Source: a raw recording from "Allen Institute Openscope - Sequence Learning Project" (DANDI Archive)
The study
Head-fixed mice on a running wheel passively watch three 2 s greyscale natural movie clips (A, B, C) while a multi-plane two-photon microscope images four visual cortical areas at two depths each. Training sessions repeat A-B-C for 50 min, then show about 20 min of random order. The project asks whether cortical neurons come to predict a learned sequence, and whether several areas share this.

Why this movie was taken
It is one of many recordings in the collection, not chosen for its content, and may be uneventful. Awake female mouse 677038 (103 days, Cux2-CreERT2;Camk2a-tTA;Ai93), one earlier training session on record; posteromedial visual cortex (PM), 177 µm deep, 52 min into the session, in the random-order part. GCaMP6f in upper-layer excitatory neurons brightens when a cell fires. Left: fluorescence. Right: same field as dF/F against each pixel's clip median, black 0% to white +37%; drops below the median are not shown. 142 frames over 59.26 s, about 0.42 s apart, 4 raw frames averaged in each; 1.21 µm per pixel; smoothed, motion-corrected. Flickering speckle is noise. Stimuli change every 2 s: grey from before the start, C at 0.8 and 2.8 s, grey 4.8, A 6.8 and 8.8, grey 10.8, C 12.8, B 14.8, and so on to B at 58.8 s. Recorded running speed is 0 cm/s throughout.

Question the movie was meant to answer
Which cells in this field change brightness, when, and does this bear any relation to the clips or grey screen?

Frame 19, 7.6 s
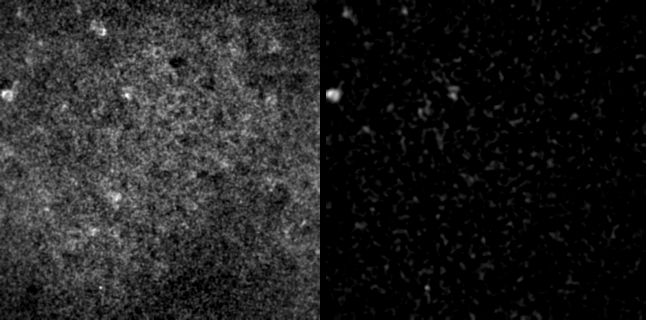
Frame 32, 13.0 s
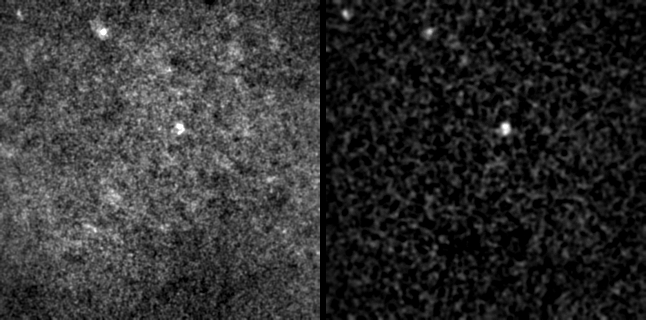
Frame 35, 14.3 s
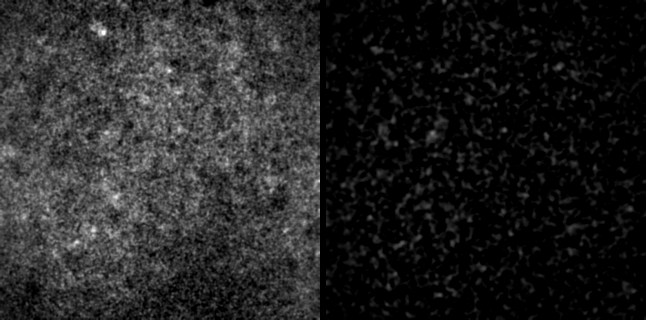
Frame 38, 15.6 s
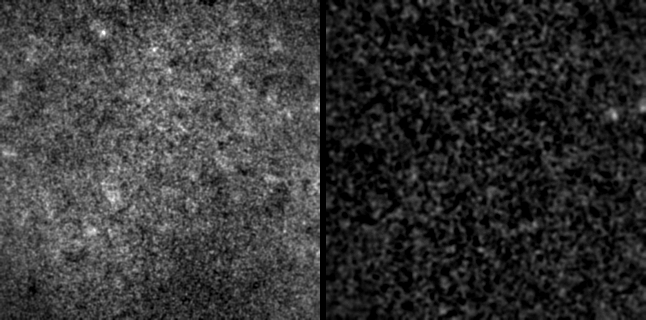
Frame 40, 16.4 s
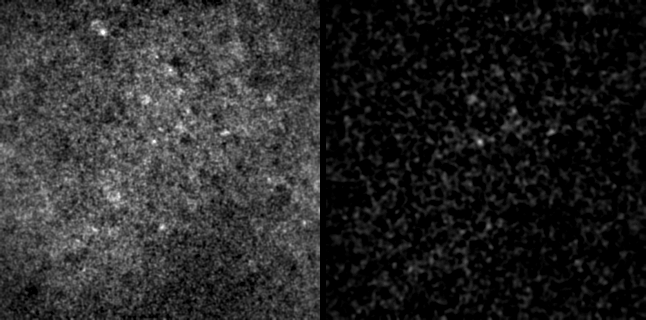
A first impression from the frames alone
All named rises of the dominant neuron fall close to the 2 s stimulus beat, whichever clip is shown, and some seem to start before the change. The notes conclude that this cell fits no clip, but its onsets cluster by phase. The large rises at 20.6, 23.1, 28.6, 33.2 and 48.8 s and the smaller ones at 27.3, 35.3 and 59.3 s all lie between about 0.2 s before and 0.5 s after a scheduled change. The modest early rises in the first C and at 13.0 s do too. None begins mid-stimulus, although the cell skips many changes. At 28.6 s the processes are lit, and they are almost dark by 29.0 s, so that burst largely preceded any visual response to the 28.8 s change. Inference: the cell may be gated by the regular transition time, with clip identity mattering little. Timing stays predictable even in random order, so some firing could be anticipatory. The clustering was noticed after the fact, frames are 0.42 s long, and late-clip content could drive the early onsets.

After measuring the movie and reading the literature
One cell's bursts hug the clip changes
In one minute of recording, a brain cell in a mouse's visual cortex began all ten of its clear bursts close to a change of clip: seven followed the openings of two of the three clips, and three came around or just before a change, too few to show anticipation.

The tests that would settle the meaning cannot be run here: the full random block in raw frames, exact monitor times, eye and pupil traces, and changes that are jittered or omitted. What follows concerns one cell and ten events.

The observation holds. The dominant neuron's 10 clear onsets, at 50 and 60 units, all lie between about 0.2 s before and 0.5 s after a change; none begins in mid-stimulus. Ten random times would fit so short an arc with p=0.001. Against this, the pattern was chosen after the fact, the phase test fails for the largest jumps (p=0.37 at 100 units), and a 2.55 s period fits as well as 2.0 s.

Three of the ten bursts come around or before a change. At 28.58 s the cell body is at its peak and its dendrite lit; one frame later the dendrite is dark. The result depends on frame timing: a label error of 0.42 s would remove all three. The movie has its own clock, however. The whole field brightens with the clips, in a pattern predicted from this mouse's other movies (r=0.89), and in all three frames it has not yet risen. So 28.58 s is before the change, 20.59 s mostly, and 48.75 s probably. Whether that field signal is leaked light or neuropil is undecided; it is too small to make the bursts. Averaging four raw frames blurs onset times but cannot create them.

The interpretation is partly supported. Clip identity appears to matter: 3 of 5 B and 4 of 11 C openings were followed by an onset, 0 of 7 A and 0 of 7 grey (p=0.007; 0.03 by rotating the clip order). One A counts at low thresholds, and the difference is lost at 100 units. An ordinary, unreliable response to two clip openings fits best, but clip-blind gating or chance is not excluded. Three early bursts against about 2.2 expected is no evidence of anticipation.

Other cells' onsets follow changes clearly in 2 of 5 other movies, with a borderline third; counting each frame once weakens this. A pre-change excess appears in 1 of 5, with the other four at or below expectation. The cell was silent in the same field 13 days later.

No source paper was found, and the record is silent. The nearest opened paper reports V1 cells peaking at onset or just before the next transition after sequence training; in PM, passive pre-stimulus ramps were judged evoked, not predictive. What remains new is one example cell.

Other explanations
1. Generic transition gating regardless of clip (about 0.13). FOR: 10 of 10 onsets near changes. AGAINST: 0 of 14 A and grey openings answered, p=0.007, though one A counts at low threshold. Not excluded.
2. Anticipation of the 2 s beat (about 0.05). FOR: 3 of 10 bursts around or before a change, one certain. AGAINST: about 2.2 of 10 expected by chance in the last 0.45 s; 27 of 30 changes had none; 4 of 5 other movies show no pre-change excess. The required test, many trials with jittered or omitted changes, cannot be run.
3. Late-clip content drives the early bursts (part of the best explanation, open). 2 of 3 fall late in A, but most A endings give none; 1 late in C.
4. Spontaneous or arousal bursts falling near changes by chance, including post-hoc selection (about 0.2). FOR: threshold dependence, bursts concentrated at 20-36 s. AGAINST: p=0.001 for the arc. Running is zero; pupil is not in this record.
5. Screen light, neuropil or averaging (about 0.02 as cause of bursts). The whole field follows the clips (main predicted from this mouse's two other movies at r=0.89), nearly equally in bright and dim pixels in this mouse (20.6 versus 23.5; 13.2 versus 12.7), which suits leaked screen light. It is not so in other3 and other5, where change grows with brightness (7.1 to 15; 9.5 to 26.3), so diffuse neuropil is not excluded. It is about 20 units and ring-subtracted; bursts are 170-250 units and fill the dendrite.

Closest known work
Nearest: PMC10849505 (opened, passages read). V1 layer 2/3 sequence learning: after training, more cells peak at or near stimulus onset or immediately before the next element transition. Same: activity gathers around transitions, including just before. Differs: V1, 250 ms gratings in a fixed order, population result.
PMC13496207 (opened, passages read): layer 2/3 in PM and parietal cortex, passive timed audio-visual gratings with varied intervals. Same: area and question. Differs: graded ramps in many cells; concludes they are stimulus-evoked, not predictive.
PMC8397750 (opened, passages read): V1 responses to natural movies are sparse, timed episodes with unstable gain. Same: sparse, skipped responses. Differs: V1, no transition analysis.
PMC10619982 (not opened, abstract only): movie-segment selective firing.
Left as new: only one PM cell's example with randomised 2 s clips; no general result.

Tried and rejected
Screen light or neuropil as cause of the bursts: rejected by size, ring subtraction and timing. Frame-label error: a shift of 0.42 s would remove every pre-change burst; rejected for 28.58 s, mostly for 20.59 s by the field clock, open for 48.75 s. Averaging: each frame pools 4 raw frames (0.42 s), so it blurs onset times and can move an onset by up to one frame, but cannot create a burst of 170-250 units with a lit dendrite. The 59 s excerpt can create apparent rhythm from 10 events; only the full block answers that. Full independence from clip identity: disfavoured, not excluded. Retest 13 days later: field registers (0.76 versus 0.23), no event above three noise SD. Search on screen-light contamination: nothing useful.

